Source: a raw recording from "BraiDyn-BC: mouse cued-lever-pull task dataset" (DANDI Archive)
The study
25 water-restricted, head-fixed mice learned over 15 sessions to pull a lever with the right forelimb within 1 s of a tone and hold it for water, while the dorsal cortex was imaged.

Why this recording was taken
It is one of many, collected to link cortex-wide activity to behaviour during learning; this excerpt was not chosen for what it shows. Awake female VGluT1-Cre::Ai162 mouse, 109 days old, training day 1. GCaMP6s in excitatory neurons reports population calcium, not single cells, through the intact skull. Olfactory bulbs at top, visual cortex at bottom, left hemisphere on the left. Left panel: blue-excited fluorescence, fixed contrast. Right panel: blue minus violet dF/F (less blood-flow signal, some remains on vessels), against each pixel's 25th percentile in this clip, -4.8% (black) to +25.6% (white). 199 frames, 0-59.4 s, about 0.3 s apart, each averaging 9 raw frames, so faster changes are blurred. Scale not recorded. Tones (0.2 s): 3.9 and 57.2 s (successful pulls; water at 4.2 and 57.6 s), 51.3 s (missed). Lever recorded as pulled at 4.2-5.1, 8.6-28.8 and 57.6-58.3 s, with other brief pulls between 7.6 and 58.9 s.

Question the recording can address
How does activity across the dorsal cortex relate to tones, lever pulls, licking, water and body movement early in training?

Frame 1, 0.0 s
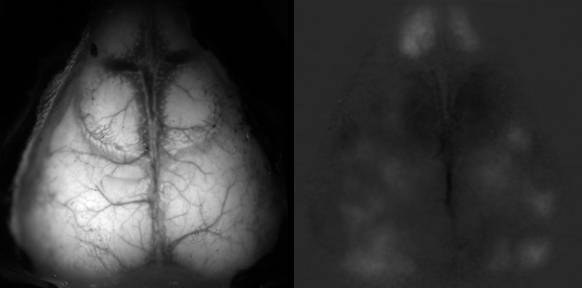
The excitatory (VGluT1-lineage) neurons of both dorsal cortical hemispheres are in a quiet, pre-trial state, about 4 s before the first tone. Calcium enters these neurons when they spike and receive synaptic input, and GCaMP6s brightens as it binds that calcium. Each cortical patch therefore sums the cell bodies, dendrites and axons of many neurons, with a decay that outlasts the spiking. Frontal motor areas, the somatosensory cortex behind and beside them, midline retrosplenial cortex and posterior visual cortex exchange signals with one another and with the thalamus. A tone, a right-forelimb pull (expected to engage mainly left sensorimotor cortex), licking and arousal could therefore each recruit different but overlapping networks. On training day 1, the tone probably has little learned meaning.

Most cortex now sits near its low reference level, and medial frontal cortex lies slightly below it, giving no sign of strong motor recruitment. Weak patches of activity persist in posterior, probably visual, cortex and in lateral sensory regions, consistent with spontaneous activity in an awake animal. The olfactory bulbs are the most active, the left more than the right, possibly from sniffing or odour input, though no breathing record confirms this. The dark midline strip follows the venous sinus and probably reflects residual blood signal rather than neuronal silence.

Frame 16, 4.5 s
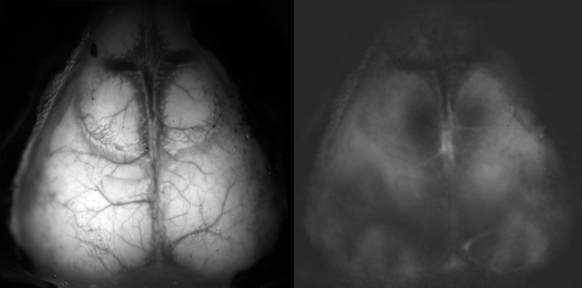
Within about 0.6 s of the tone, excitatory neurons across both hemispheres became active together, most strongly in somatosensory and lateral frontal sensorimotor cortex. Up to 3.6 s, the cortex showed only weak, shifting patches, including paired activity in lateral sensory and retrosplenial areas, while the olfactory bulbs faded to slightly below reference.

Lick contacts are recorded from 4.3 s, and body movement over 4-6 s averages about 2.3 times the session mean, against 0.3-0.4 before. Limb and postural feedback, licking and an arousal-linked rise in excitability therefore probably combine; widespread two-sided cortical activity around movement is known from another mouse task (PMC8324299). A right-forelimb command alone should favour left sensorimotor cortex, yet the right is at least as active. The sample at tone onset barely changes and the main rise comes with the pull, but tone, pull, licks and water fall within about 0.4 s, so their contributions cannot be separated here. Medial frontal cortex stays less active on both sides, so the recruitment is not uniform.

The midline sinus and several vessels brighten already at 4.2 s, ahead of most cortex. Rapid blood-volume change or brain movement toward or away from the camera, accompanying the pull and licking, is likely and may add to the diffuse rise.

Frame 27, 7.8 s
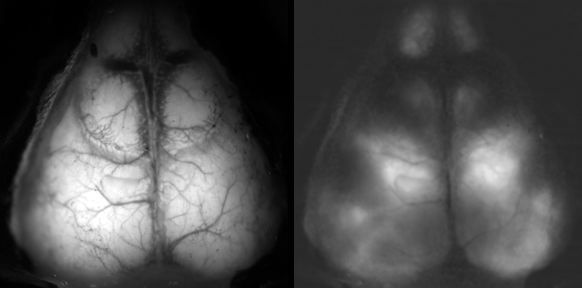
The cortex passed through two episodes of activity: the trial response faded after the lever was released at 5.1 s, then a stronger, untoned one built up. Lateral frontal cortex quietened first, reaching reference by 6.0 s, when only moderate somatosensory activity remained. The olfactory bulbs had meanwhile become active by 5.7 s and stayed so, perhaps through renewed sniffing.

From 6.6 s, paired somatosensory areas, probably limb and trunk representations, strengthened together with a weaker medial frontal pair, and posterior, probably visual, cortex joined at moderate strength, most strongly laterally, between 7.2 and 7.8 s. The rise began about 1 s before the brief pull at 7.6 s, so that pull cannot have started it, although the largest step falls in the sample containing the pull. Body movement over 6-8 s averages 2.2 times the session mean and no licks are recorded, so self-initiated limb or postural movement and its sensory feedback fit the bilateral form. Late arousal probably recruits visual cortex; preparation to pull could contribute.

The sinus faded to reference by 5.4 s and flashed again at 7.5 s, as brightly as at 4.5 s. Such brief flashes around pulls fit brain movement or rapid blood shifts better than slow blood-volume change.

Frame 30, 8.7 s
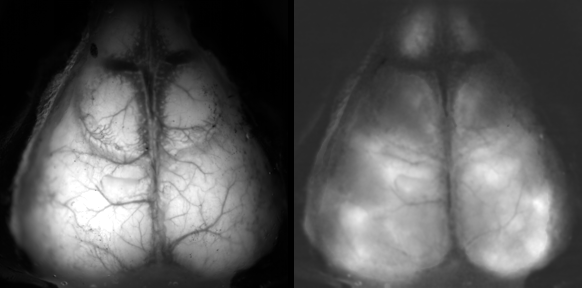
Excitatory activity now spreads from the paired somatosensory areas to nearly the whole posterior cortex, in two phases. From 7.8 to 8.4 s, the somatosensory areas held steady while posterolateral patches, probably lateral visual and neighbouring association or auditory areas, strengthened. Retrosplenial and medial visual cortex stayed low until 8.4 s, then rose together by 8.7 s with medial frontal cortex, and visual activity about doubled.

This late step coincides with the long pull recorded from 8.6 s, but it is bilateral and mainly posterior, unlike a simple right-forelimb command. Body movement stays near twice the session mean, so a wider movement with an arousal surge, perhaps through noradrenergic and cholinergic input, is more likely. In other mice, running onset first depolarizes primary visual cortex (PMC5883328), and visual motion is also possible. The averaging hides whether the step preceded the pull.

The sinus rises less than the cortex beside it, so a vessel flash is not the main cause. The olfactory bulbs and lateral frontal cortex rise only slightly, so the surge is not uniform.

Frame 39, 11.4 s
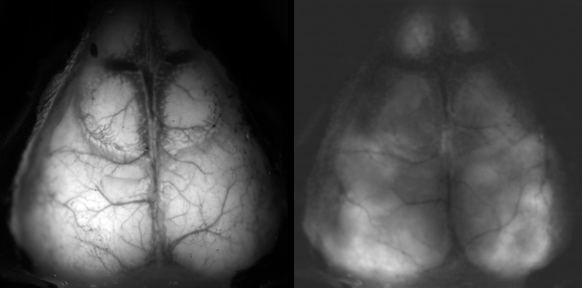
The cortex shifts from broad activation to a posterior-lateral pattern while the lever remains recorded as pulled. Excitatory neurons in the paired limb and trunk somatosensory areas fade from 9.0 s to about half by 10.2 s and about a third by 11.4 s; retrosplenial cortex declines in parallel. Visual cortex instead strengthens on both sides to about 9.3-9.9 s, then fades slowly. By 11.4 s the centre of right visual cortex has dimmed more than its surround.

A steady lever state therefore does not sustain strong sensorimotor activity. Nor does movement alone, because body movement still averages about twice the session mean. The onset of a movement and the changing touch it brings may drive these areas more than continued movement does, or adaptation may follow. Lateral somatosensory cortex, possibly face or whisker areas, stays moderately active. Visual input or lingering arousal could prolong the posterior response, and slow GCaMP6s decay stretches its tail. Vessels darken as activity falls, so residual blood absorption may deepen the decline.

The olfactory bulbs briefly part company: the left falls from 9.9 to 10.5 s while the right, weaker until then, rises, and the left recovers by 11.1 s. Uneven nasal airflow or odour drive could do this, as could an uncorrected blood or movement signal.

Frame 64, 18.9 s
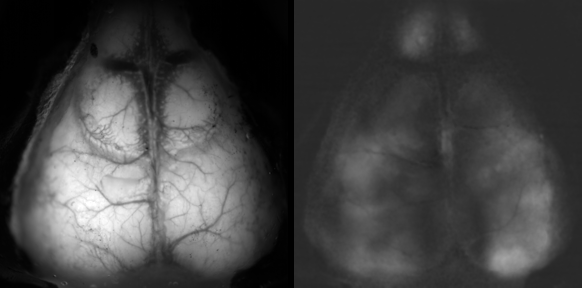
Visual cortex goes through a renewed bout of activity during the continuous lever pull, without a tone or water. Excitatory neurons there fall close to reference by 12.3 s, become strongly active on both sides by 13.8 s and peak by 14.1-14.7 s, then lose most of the response by 15.6 s. The right stays stronger, and a small rebound follows near 16 s. The dim centre of right visual cortex joins the surge, so it was not a fixed optical shadow, and a fall followed by a rebound cannot be a GCaMP6s tail. Because frontal and retrosplenial cortex rise only slightly, this resembles a visual or locally spontaneous event more than the wider state at 8.7 s; eye movements or an arousal change could contribute. Body movement is about twice the session mean throughout, so it does not mark this bout.

Paired medial parietal or trunk somatosensory patches, stronger on the right, persist from 12.6 to 15.0 s, then weaken. Lateral somatosensory and lateral frontal cortex rise together at 17.7-18.0 s, just after lick contacts at 17.3-17.5 s, so tongue, jaw or facial movement probably drives them. They subside by 18.9 s, leaving a right posterior visual focus. The left olfactory bulb drops again at 12.6-12.9 s, while the right does not, then recovers.

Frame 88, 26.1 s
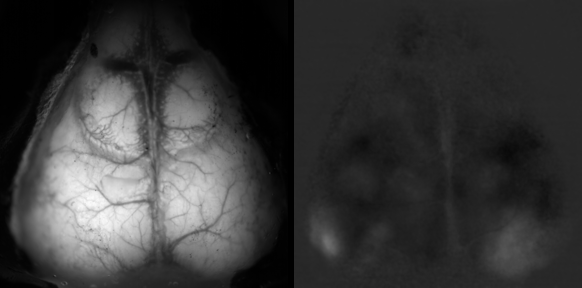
The cortex moves from a broad active state into quiet while the lever stays recorded as pulled, so a sustained pull does not require strong dorsal cortical activity. Visual cortex falls to reference by 19.8 s, with lateral somatosensory cortex still weakly active. Much of both hemispheres then rises at 21.6-22.5 s, most strongly posterolaterally, with left lateral somatosensory cortex, perhaps whisker or face, leading at 21.9 s. No lick contact accompanies this rise; the only one in the interval is at 20.2 s. The olfactory bulbs peak later, at 23.1 s, as lateral frontal and somatosensory activity is already falling, and are below reference by 24.3 s. Body movement drops in step, from about twice the session mean before 22 s to slightly below the mean at 24-26 s, so pausing movement, and perhaps sniffing and whisking, fits the quiet; residual blood signal could deepen the dips.

Visual activity outlasts this decline and rebuilds on the right alone, to a maximum at 25.2 s. A compact left far-lateral patch, perhaps auditory, lateral visual or association cortex, appears at 25.5-25.8 s and persists at 26.1 s. With no tone or water, these one-sided events are probably spontaneous or driven by unrecorded sensation.

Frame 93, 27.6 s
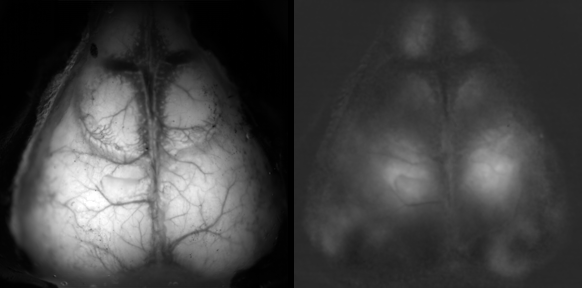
The cortex leaves its quiet state through a bilateral sensorimotor activation, again without tone, lick or water and with the lever still recorded as pulled. The olfactory bulbs turn first, rising from below reference at 26.4 s to clearly active by 27.0-27.3 s, perhaps as sniffing resumes. Excitatory neurons in the paired limb and trunk somatosensory areas rise weakly at 27.3 s, then surge by 27.6 s with a weaker medial frontal pair.

Active bulbs also preceded the somatosensory build-up before 7.8 s, which would fit recurring arousal with self-initiated body movement; movement over 26-28 s averages 1.4 times the session mean, up from 0.9 in the quiet state. The right side is slightly stronger, so a right-forelimb command alone is again unlikely. A postural shift preceding lever release at 28.8 s is possible.

Visual cortex has not joined by 27.6 s: the right visual focus fades by 27.0 s, and at 27.6 s the right is weakly active mainly around a dim centre, while the left far-lateral patch persists throughout. This selectivity argues against a uniform brain-movement or blood artefact.

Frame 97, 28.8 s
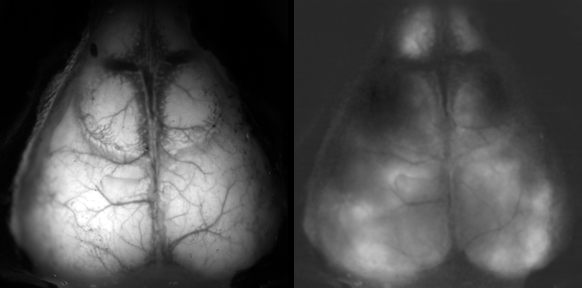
The sensorimotor activation turns into a broad posterior state just before the lever is released. Excitatory neurons in the paired limb and trunk somatosensory areas peak at 27.9 s, fall by about a fifth by 28.5 s on both sides alike, and then hold, with a tail that GCaMP6s decay probably lengthens. As they weaken, lateral visual and posterolateral cortex rises on both sides from 28.2 s and slightly exceeds them by 28.8 s, while retrosplenial and medial visual cortex rises more weakly.

This repeats the somatosensory-then-posterior order of 7.8-8.7 s, here without a new pull, so pull onset is not needed. Body movement near the session mean, followed by arousal or visual motion, fits; preparation for release remains possible.

Lateral frontal cortex instead falls below reference, more on the left, while medial frontal cortex stays moderately active and the bulbs strengthen, the left more. No lick contacts are recorded here, so reduced orofacial drive could explain the frontal dip, as could local inhibition or residual blood absorption.

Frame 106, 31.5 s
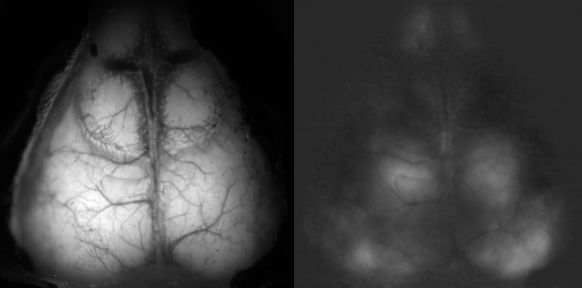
The cortex lets its broad posterior state subside after lever release, then produces a second, more focal bout. Visual, posterolateral and retrosplenial activity weakens to 30.0 s, while the paired limb and trunk somatosensory areas stay moderately active. By 30.3-30.6 s, excitatory neurons in those areas surge on both sides, as does right lateral visual cortex. No tone, water, lick or lever pull is recorded with this bout, so right-forelimb lever movement is not needed for strong bilateral somatosensory activity. Body movement over 30-32 s averages 1.6 times the session mean, which supports another postural or limb movement and its sensory feedback. By 31.5 s, medial frontal and retrosplenial cortex are near reference, leaving fading somatosensory and lateral visual patches. GCaMP6s decay probably prolongs these.

The olfactory bulbs drop by 29.7 s and do not join the bout, so bulb activity is not a required prelude to somatosensory activation, weakening the pattern suggested at 27.6 s. Lateral frontal cortex stays dim on both sides through the bout, then recovers, the left sooner. This slow dip fits delayed blood inflow incompletely corrected, though reduced local firing remains possible.

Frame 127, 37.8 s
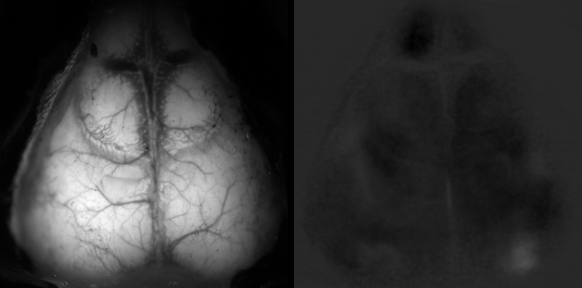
The cortex completes one more sensorimotor-to-posterior bout, this time with brief lever pulls, then settles into quiet. The 31.5 s response fades by 32.4 s. Excitatory neurons in the paired limb and trunk somatosensory areas rise again at 33.0 s, just after a pull at 32.8-33.0 s, and stay active through a second pull at 33.5 s. Posterior cortex and both olfactory bulbs follow by 33.6 s. By 34.8 s the somatosensory areas are near reference, while visual and retrosplenial activity lingers, more on the left. No tone, lick or water occurs, so a brief self-initiated pull with its sensory feedback, followed by longer arousal or visual drive, fits. Both sides respond, although the pull uses the right forelimb. Lateral frontal cortex dips at 33.9-34.2 s while somatosensory cortex is still active; inhibition, reduced orofacial drive or delayed blood inflow could each contribute.

The quiet state is not silent: small left medial visual patches appear at 35.1-35.7 s, and paired lateral somatosensory patches, perhaps whisker or face areas, at 36.0-36.9 s. Another brief pull at 36.9 s brings little limb-area response, so a pull alone does not guarantee a bout. By 37.8 s mainly a right lateral visual focus remains, probably spontaneous or sensory-driven. Both bulbs drop, recover and drop again, the left more deeply, perhaps with interrupted sniffing.

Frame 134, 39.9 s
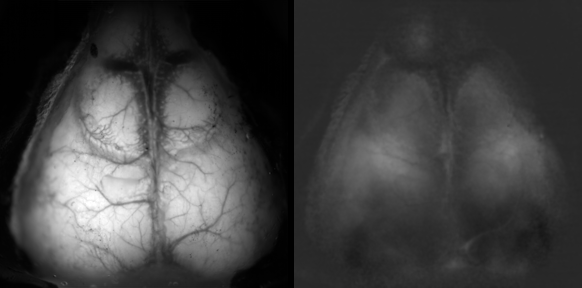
The cortex leaves its quiet state in two steps: first lateral somatosensory activity, then an abrupt bilateral sensorimotor rise with a lever pull and a lick. Excitatory neurons in right lateral somatosensory cortex, probably a whisker or face area, become active by 38.1-38.4 s. The left counterpart strengthens more by 39.0-39.3 s, and weakens slightly by 39.6 s. Whisking or facial movement would fit, since no lick contact is recorded yet. By 39.9 s activity spans the limb and trunk somatosensory areas and, more weakly, frontal cortex on both sides. This follows a pull at 39.7-39.9 s and coincides with a lick contact at 39.9 s, with no tone or water, so pulling, licking and their sensory feedback probably drive it. The facial-area activity that precedes it may belong to the same self-initiated act.

The right visual focus fades, and the surrounding cortex falls well below reference by 39.0 s. Delayed blood inflow could contribute, but left visual cortex dips too without a comparable focus, so reduced shared drive is also plausible. Visual cortex still lags at 39.9 s. The left bulb recovers by 39.3 s and is weakly active at 39.9 s, perhaps as sniffing resumes. The sinus and vessels flash at 39.9 s as they did with the first licks at 4.2-4.5 s, so brain movement or a rapid blood shift adds to the final rise.

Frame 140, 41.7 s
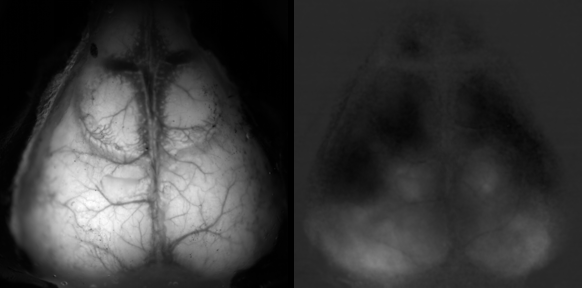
The cortex passes from sensorimotor activation into a visual-dominated state, without tone or water. Excitatory neurons in the paired limb and trunk somatosensory areas peak around 40.2 s, after the pull at 39.7-39.9 s, then fade through another brief pull at 40.7 s, which brings no new limb-area rise. By 41.7 s only medial patches, probably trunk or parietal cortex, remain. Left posterolateral cortex joins by 40.2 s and the right strengthens by 40.8 s. Visual cortex follows more broadly by 41.1 s, the right around its dim centre, and the left is strongest at 41.7 s. This repeats the earlier somatosensory-then-posterior order. Body movement at 40-42 s averages 1.8 times the session mean, so movement followed by arousal or visual drive fits. The vessel flash has faded by 40.2 s while somatosensory activity still strengthens, so that part of the rise is probably neural.

Lateral frontal cortex weakens from 40.5 s, once the single lick contact at 39.9 s has passed, and with lateral somatosensory cortex falls well below reference by 41.7 s. Reduced orofacial drive, inhibition or delayed blood inflow could contribute. The bulbs rise to 41.1 s, then collapse by 41.4 s; this is fast for GCaMP6s decay alone, so a blood or movement contribution is likely.

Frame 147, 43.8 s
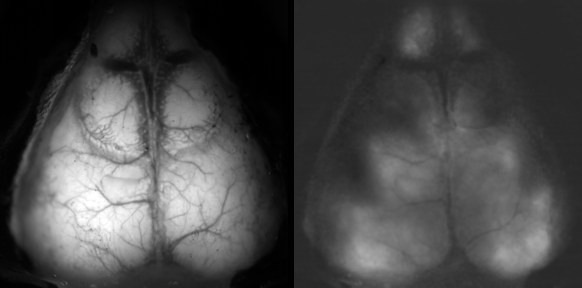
The cortex reactivates in two stages after a brief lull, each stage following a short lever pull, without tone, lick or water. At 42.0 s the bulbs and lateral somatosensory cortex sit well below reference, and visual activity has shrunk to a weak left-dominated band with a compact medial patch. By 42.3 s, just after a pull at 42.1 s, excitatory neurons in the paired limb and trunk somatosensory areas rise again. Right posterolateral visual cortex surges by 42.6 s, while retrosplenial cortex rises only slightly. A second step follows at 43.5-43.8 s, after a pull at 43.2-43.4 s: both bulbs become strongly active, somatosensory activity strengthens, and medial frontal and retrosplenial cortex join. A focus at the anterolateral edge of the right limb area, perhaps forelimb cortex, stands out at 43.8 s; being on the same side as the pulling limb, it may reflect the left forelimb or posture.

Body movement over 42-44 s averages 2.4 times the session mean, so the pulls are probably part of a larger movement, with wider arousal and perhaps renewed sniffing. The left lateral somatosensory area, probably whisker or face cortex, lags and stays low at 43.8 s, so the drive is selective and strong whisking is less likely. The bulbs follow the first cortical rise here, further weakening the idea that they lead. Darker vessel lines show residual blood absorption.

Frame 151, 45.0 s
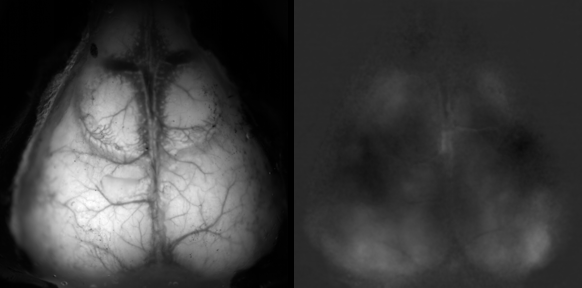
The cortex ends this bout by withdrawing sensorimotor activity, while lateral frontal areas switch on weakly, again without tone or water. No pull or lick is recorded from 43.4 s to 45.0 s, and body movement over 44-46 s is back near the session mean, so the withdrawal fits a movement that has ended. Excitatory neurons in the paired limb and trunk somatosensory areas stay active to 44.1 s, including the right forelimb-like focus, then fade from 44.4 s and are near or below reference by 45.0 s. A left medial patch, perhaps hindlimb or trunk cortex, lingers to 44.7 s. Visual and posterolateral cortex dims but outlasts them; its right lateral focus partly rebounds at 45.0 s, which GCaMP6s decay alone cannot explain.

Both lateral frontal areas, below reference at 44.4 s, become weakly active by 45.0 s as lateral somatosensory cortex sinks on both sides. Jaw or tongue movement that misses the lick sensor is possible, but so is recovery from delayed blood inflow. The bulbs hold to 44.4 s, then collapse within 0.6 s, perhaps as sniffing pauses, with a probable blood or movement contribution to the speed. The midline sinus fades together with the cortex, though it remains visible at 45.0 s when the limb areas are already at reference.

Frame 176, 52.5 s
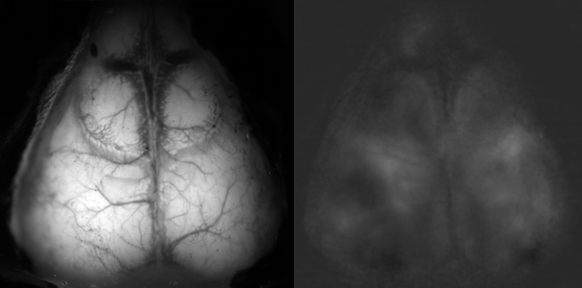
The cortex passes from a movement bout through an opposed frontal-posterior state to a broad rise after the missed tone. At 45.6 s, after a brief pull at 45.4 s, excitatory neurons in both limb and trunk somatosensory areas and lateral visual cortex become active again and peak by 45.9 s; a smaller response follows a pull at 46.7 s and fades by 47.7 s while the bulbs stay strong. From 48.0 s both lateral frontal areas switch on, near the tongue-jaw motor area mapped in other mice (PMC6859494), and by 48.6 s limb somatosensory cortex is below reference. No lick contact or pull occurs, and body movement drops to 0.6-0.8 of the session mean, so this is a state of relative stillness rather than overt licking; unseen jaw movement or expectation could engage frontal cortex.

Both visual cortices, near reference at 50.1 s, fall to the display floor by 51.0 s, while a paired midline retrosplenial strip is briefly active at 50.4-50.7 s. Loss of shared drive, eye closure or inhibition is possible, with residual blood absorption deepening the dip. After tone onset at 51.3 s the cortex stays almost unchanged until 51.9 s, when a lick contact coincides with a vessel flash. Lateral frontal cortex is active on both sides at 51.9-52.2 s and somatosensory areas rise by 52.2 s, so water is not needed for wide recruitment. By 52.5 s the left frontal side has subsided and visual cortex has recovered only partly, with small posterior patches still dim. The response follows the lick and movement more closely than the tone, although a delayed arousal effect of the sound remains possible.

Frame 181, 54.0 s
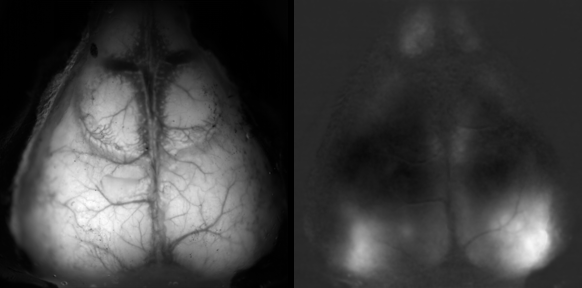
The cortex lets its post-tone sensorimotor activity die away, then produces an abrupt visual event on both sides. Excitatory neurons in the limb and trunk somatosensory areas fade from 52.8 to 53.7 s, a small right lateral focus, perhaps whisker or face cortex, lingering to 53.4 s. Left posterolateral visual cortex stirs weakly at 53.7 s. By 54.0 s both visual cortices surge, the right more strongly, peaking where it had been below reference.

Such a rise within one 0.3 s sample suggests strongly synchronous input. It comes 2.7 s after the missed tone, without water, lick or pull, so an eye movement, eye opening, unrecorded visual change or spontaneous event is more likely than a sound response. Release from suppression could amplify it. A brief epileptiform discharge, seen in some GCaMP6 mouse lines but usually strongest in anterolateral cortex (PMC5604087), is a less likely possibility that one event cannot settle. Limb somatosensory cortex, already falling, drops only slightly further; a weak midline patch, right-dominated, joins. The bulbs strengthen from 53.4 s, left more, perhaps with sniffing.

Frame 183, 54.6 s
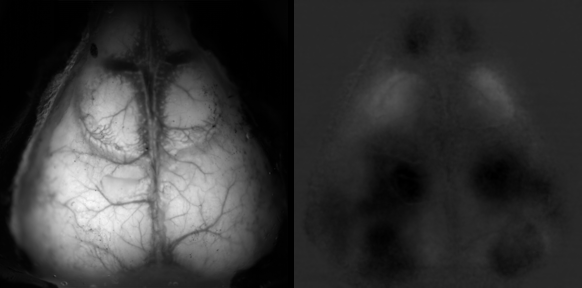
The cortex reverses within 0.6 s, from a visual-dominated event to a frontal-active, posterior-low state, without tone or water. Excitatory neurons in both visual cortices lose more than half their response by 54.3 s, the left faster, as both lateral frontal areas become active. By 54.6 s the frontal response persists, but visual cortex has fallen below reference, mainly in central patches, the left deeper. Limb and trunk somatosensory cortex sinks further below reference, and the weak midline patch has nearly gone by 54.3 s.

This restores the opposed pattern seen around 51.3 s, so it is probably a recurring network state. As then, no lick contact or pull is recorded, and body movement over 54-56 s is only 0.4 of the session mean, so licking is unlikely to sustain the frontal activity; expectation, postural quiet or jaw movement that misses the sensor is possible, while input to visual cortex ends or local inhibition follows the burst. The bulbs drop below reference too, perhaps as sniffing pauses.

In other GCaMP6s mice the signal takes roughly 0.4-0.65 s to halve (PMC4177405), so decay alone cannot carry visual cortex from its peak to below reference in 0.6 s. A fall in ongoing activity beneath the burst, or blood or movement signals, must contribute.

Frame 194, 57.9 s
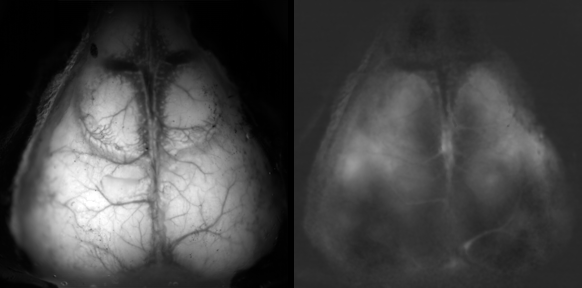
The cortex holds its frontal-active, posterior-low state for nearly 3 s, then becomes broadly active with the successful trial. Both visual cortices are strongly suppressed by 54.9 s. The suppressed area then shrinks on the left but spreads on the right until 57.0 s; the signal there sits at the display floor, so its true depth is unknown. The surge at 54.0 s was also stronger on the right, and the delay fits incompletely corrected blood inflow, though prolonged inhibition remains possible. Body movement is only 0.4-0.5 of the session mean over 54-58 s and no licks or pulls are recorded before 57.6 s, so this is again a state of stillness. The bulbs recover briefly at 55.8-56.1 s, then drop by 56.7 s.

Lateral somatosensory foci, probably whisker or face areas, strengthen on both sides by 56.4-56.7 s, before the 57.2 s tone, so the tone cannot have started them. Whisking or other facial movement would fit. Missed and successful tones both met this frontal-posterior pattern, so it does not itself predict a pull.

The tone alone brings little change by 57.3 s. From 57.6 s, with pull, licks and water, limb and trunk somatosensory areas rise on both sides and visual cortex returns to reference, while medial frontal cortex stays weaker. This repeats the 4.5 s response and fits movement, licking, sensory feedback and arousal. The bright sinus and vessels again implicate brain movement or blood signal in part of the rise, including the sudden visual recovery.

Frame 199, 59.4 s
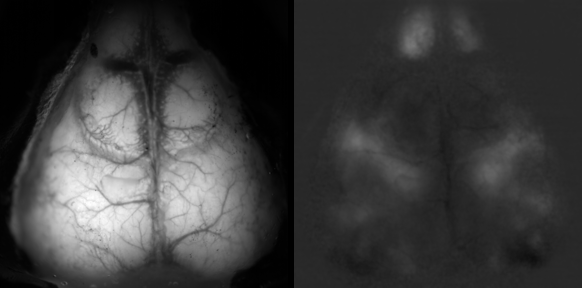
The cortex winds down the rewarded-trial response in order, with lateral frontal areas letting go before somatosensory cortex. Excitatory neurons in both regions reach their strongest activity at about 58.2-58.5 s, as lick contacts and the lever pull both end at 58.3 s. The frontal signal then fades over roughly 1.2 s and is near reference by 59.4 s, a pace compatible with GCaMP6s decay after licking-related firing drops. Limb, trunk and lateral somatosensory areas outlast it on both sides, perhaps driven by feedback from posture, as body movement over 58-60 s averages 1.6 times the session mean; the brief pull at 58.9 s brings no new rise.

The olfactory bulbs recover at 58.8 s and are clearly active by 59.1 s, left more, about 1.5 s after water. The first trial showed the same sequence and similar delay, so sniffing may resume after reward and licking, though two trials are weak evidence. Weak posterolateral visual patches appear by 59.1 s, while a small right visual focus slips slightly below reference once the bright vessels have faded, which suggests that part of the sudden visual recovery at 57.9 s was brain movement or blood signal.

